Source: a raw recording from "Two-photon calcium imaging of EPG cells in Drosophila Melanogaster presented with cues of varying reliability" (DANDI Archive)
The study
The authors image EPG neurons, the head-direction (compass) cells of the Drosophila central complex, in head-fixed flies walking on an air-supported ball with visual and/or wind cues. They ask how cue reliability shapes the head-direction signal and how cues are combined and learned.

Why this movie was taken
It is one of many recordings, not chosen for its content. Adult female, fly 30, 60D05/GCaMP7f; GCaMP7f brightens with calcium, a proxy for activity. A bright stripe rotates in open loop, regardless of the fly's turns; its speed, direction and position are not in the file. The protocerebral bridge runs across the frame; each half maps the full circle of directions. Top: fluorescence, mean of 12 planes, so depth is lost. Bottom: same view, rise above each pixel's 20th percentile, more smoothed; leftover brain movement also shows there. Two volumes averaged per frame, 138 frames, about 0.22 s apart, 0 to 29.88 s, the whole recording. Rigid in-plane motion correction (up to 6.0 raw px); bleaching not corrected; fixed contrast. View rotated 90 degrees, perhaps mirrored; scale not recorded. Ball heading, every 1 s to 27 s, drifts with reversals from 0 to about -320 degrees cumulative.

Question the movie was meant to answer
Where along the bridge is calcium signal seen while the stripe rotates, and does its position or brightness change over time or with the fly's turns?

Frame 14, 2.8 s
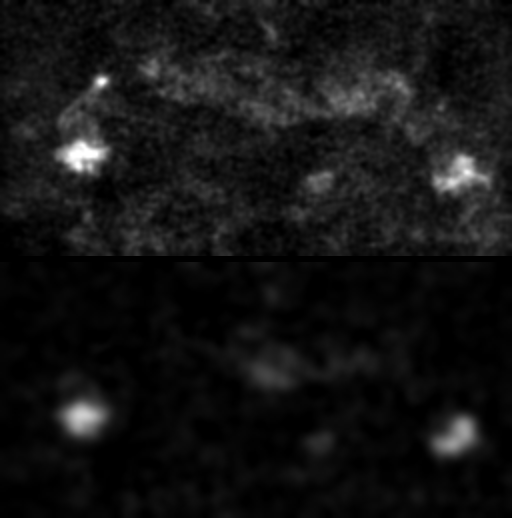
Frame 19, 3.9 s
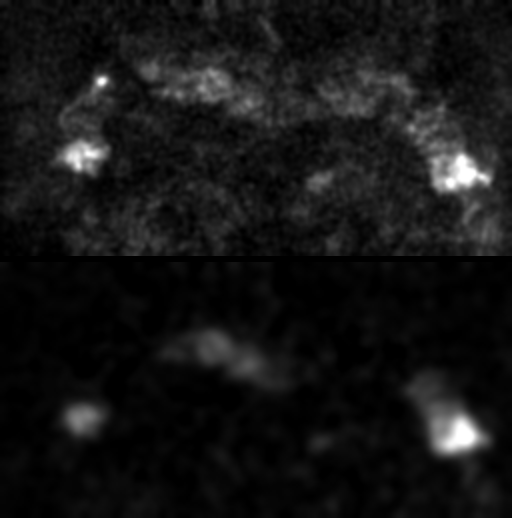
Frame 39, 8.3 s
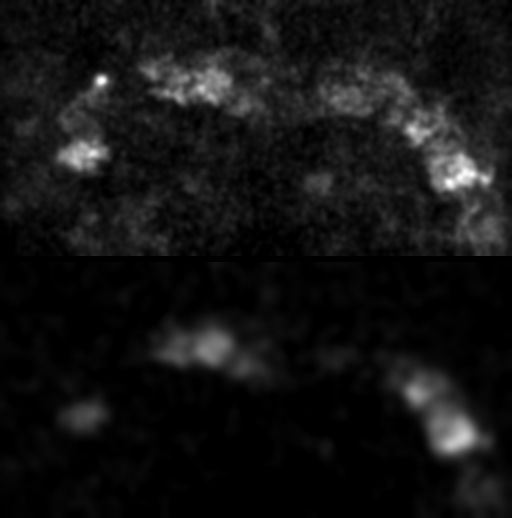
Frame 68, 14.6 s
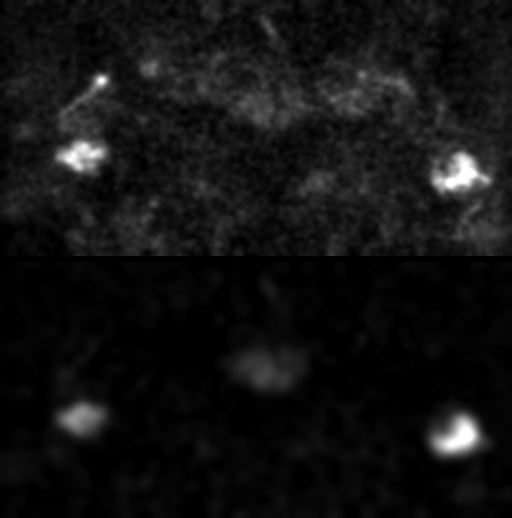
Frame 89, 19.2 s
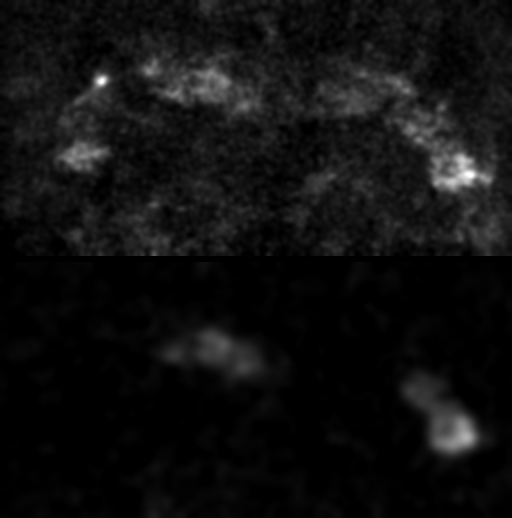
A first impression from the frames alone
EPG bump jumps about half a turn through a two-site, low-activity state. Seen: by 11.8 s one half is active laterally and the other medially, and the far lateral end is also lit. My earlier frame reading has both sites lit weakly at 12.2 s, with dim glomeruli between. By 12.6 s activity is concentrated in the opposite pairing, with only a weak remnant in the old medial glomeruli. Most other passes run through neighbouring glomeruli as a chain (8.5, 16.1, 19.6, 27.3-28.1 s). Established: ring attractors with broad inhibition can move by continuous flow or by a jump in which a new bump outcompetes the old one. Inference: here the visual input may have won by competition rather than dragging the bump. The cause could be a brief mismatch between stripe-driven and internal heading. This is a single event.

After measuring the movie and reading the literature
Compass signal briefly skips, then rejoins the stripe
Once in 30 seconds, a fly's compass signal clearly lost its single peak for about a fifth of a second and ran ahead of a steady rotation, but within about a second it was back on its earlier course, so it was a brief skip and not a lasting half-turn jump.

First, what could not be settled. Deciding between a jump and fast flow needs unaveraged volumes and the real stripe position; neither is available. The simulation that stands in for them depends on how fast calcium decays. A clean negative control was also lacking.

As the stripe rotates, this fly's compass activity sweeps the bridge at about 93 deg/s, with one active site in each half. In 1 of about 8 sweeps, at 12.21 s (frame 57), the single peak is lost. Activity is nearly flat around the circle, and a one-bump description fails more than in any other frame, though only slightly more than at frame 22. The two halves of the bridge, separate copies of the map, agree. Movement and dimming do not explain it.

It is not a lasting half-turn jump. The bump advances 114 degrees in three frames, about 54 more than steady rotation predicts, and is back on its earlier course by frame 60. Total activity hardly changes, and neighbouring sites still peak in order, which goes against a jump.

Was it abrupt? I simulated the bump with calcium decay and two-volume averaging. With a decay constant of 0.3 s, smooth flow produced the observed widely separated pattern in 0, 0 and 1 of 40 runs (114 degrees over 0.65, 0.44 and 0.22 s), and a jump in 27 of 40. With 0.5 s, very fast flow matched in 14 of 40. So abruptness is favoured, not proven. The same test shows that a plain jump can mimic two opposite sites, so the opposite site is uncertain. Its best independent support, re-brightening at frame 54, is the largest of 27 comparable frames but is missing at one of three sites, and its deconvolved position is unstable at the strongest correction.

Milder relatives occur at frames 21-22, 40, 88 and 118-119. Two of two other testable movies contain frames where both halves leave the fitted track: about five episodes in fly 64 and five in the same fly at double speed, where smear matters most. These are not proven jumps. Fixed stripe position as the trigger failed its test.

The cause is untested; competition between visual and internal heading is only a hypothesis. The nearest paper opened, PMC9286743, already describes jumps in which new activity appears before the old fades, and PMC5306390 reports jumps between identical stripes. The passages read in the source paper do not report this, but its Extended Data Fig. 7 could not be seen. What remains is a single brief skip with recovery: a modest new instance of a known behaviour.

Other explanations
1. Fast but continuous flow blurred by GCaMP7f decay and two-volume averaging (about 30%). For: order preserved; up to 14/40 simulated runs match if 114 deg is crossed in 0.22 s with tau 0.5 s. Against: 0-3/40 for slower flow.
2. True second site about opposite, with excursion near 190 deg and return (about 15%, a form of the best explanation). For: deconvolution at alpha 0.4 and 0.5, re-rise at frame 54. Simulated excursions match 26-32/40, no better than a plain jump at 27-36/40. Against: alpha 0.6; M250 did not rise.
3. Lasting half-turn jump to a new heading (under 5%): offset unchanged by frame 60.
4. Fly's own turn (about 10%, may co-occur): -61 deg on the ball from 12 to 13 s; but ball heading was constant at 18-20 s around the milder frame 88. Sampling of 1 s is too coarse.
5. Stripe behind the fly or a missing panel (about 10%, may co-occur): stripe-phase clustering not significant (p 0.12, 0.73, 0.08).
6. Brain movement (about 2%): not supported.

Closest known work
Nearest: PMC9286743 (passages opened). Its ring-attractor model moves the bump smoothly for small shifts and, beyond about 90 deg, lights the new site before the old one disappears; it cites Seelig & Jayaraman 2015 and Kim et al. 2017 for similar experimental effects. Same: jump-like transition with old and new activity together. Differs: imposed and lasting; here a single uncued event with return to track.
PMC5306390 (passages opened): reports bump jumps between two identical stripes and models sliding and jumping; here one stripe.
PMC9729112 (passages opened): open-loop bar at 18 deg/s, excluding times behind the fly; no two-site report in passages read.
PMC5328262 (passages opened): models stripe crossing of a rear blind arc and switching between stripes.
PMC11349202 (passages opened): two-bar model keeps one bump.
PMC9584540: abstract only, not opened; stable multi-bump theory.
What is left as new: one example of a brief skip followed by recovery during steady single-stripe rotation.

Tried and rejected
PCA phase unwrapping suggested a backward turn; rejected because phase is undefined near the origin. A fixed-stripe-phase trigger looked likely from frames 22, 40 and 57 but failed permutation tests. My earlier reading that smear cannot place a second site ahead of the bump was too strong: simulated 114-deg jumps give apparent separations of 144-156 deg (median). Deconvolution at alpha 0.6 was unstable. Brain movement rejected. A first simulation script failed with a coding error and was corrected.

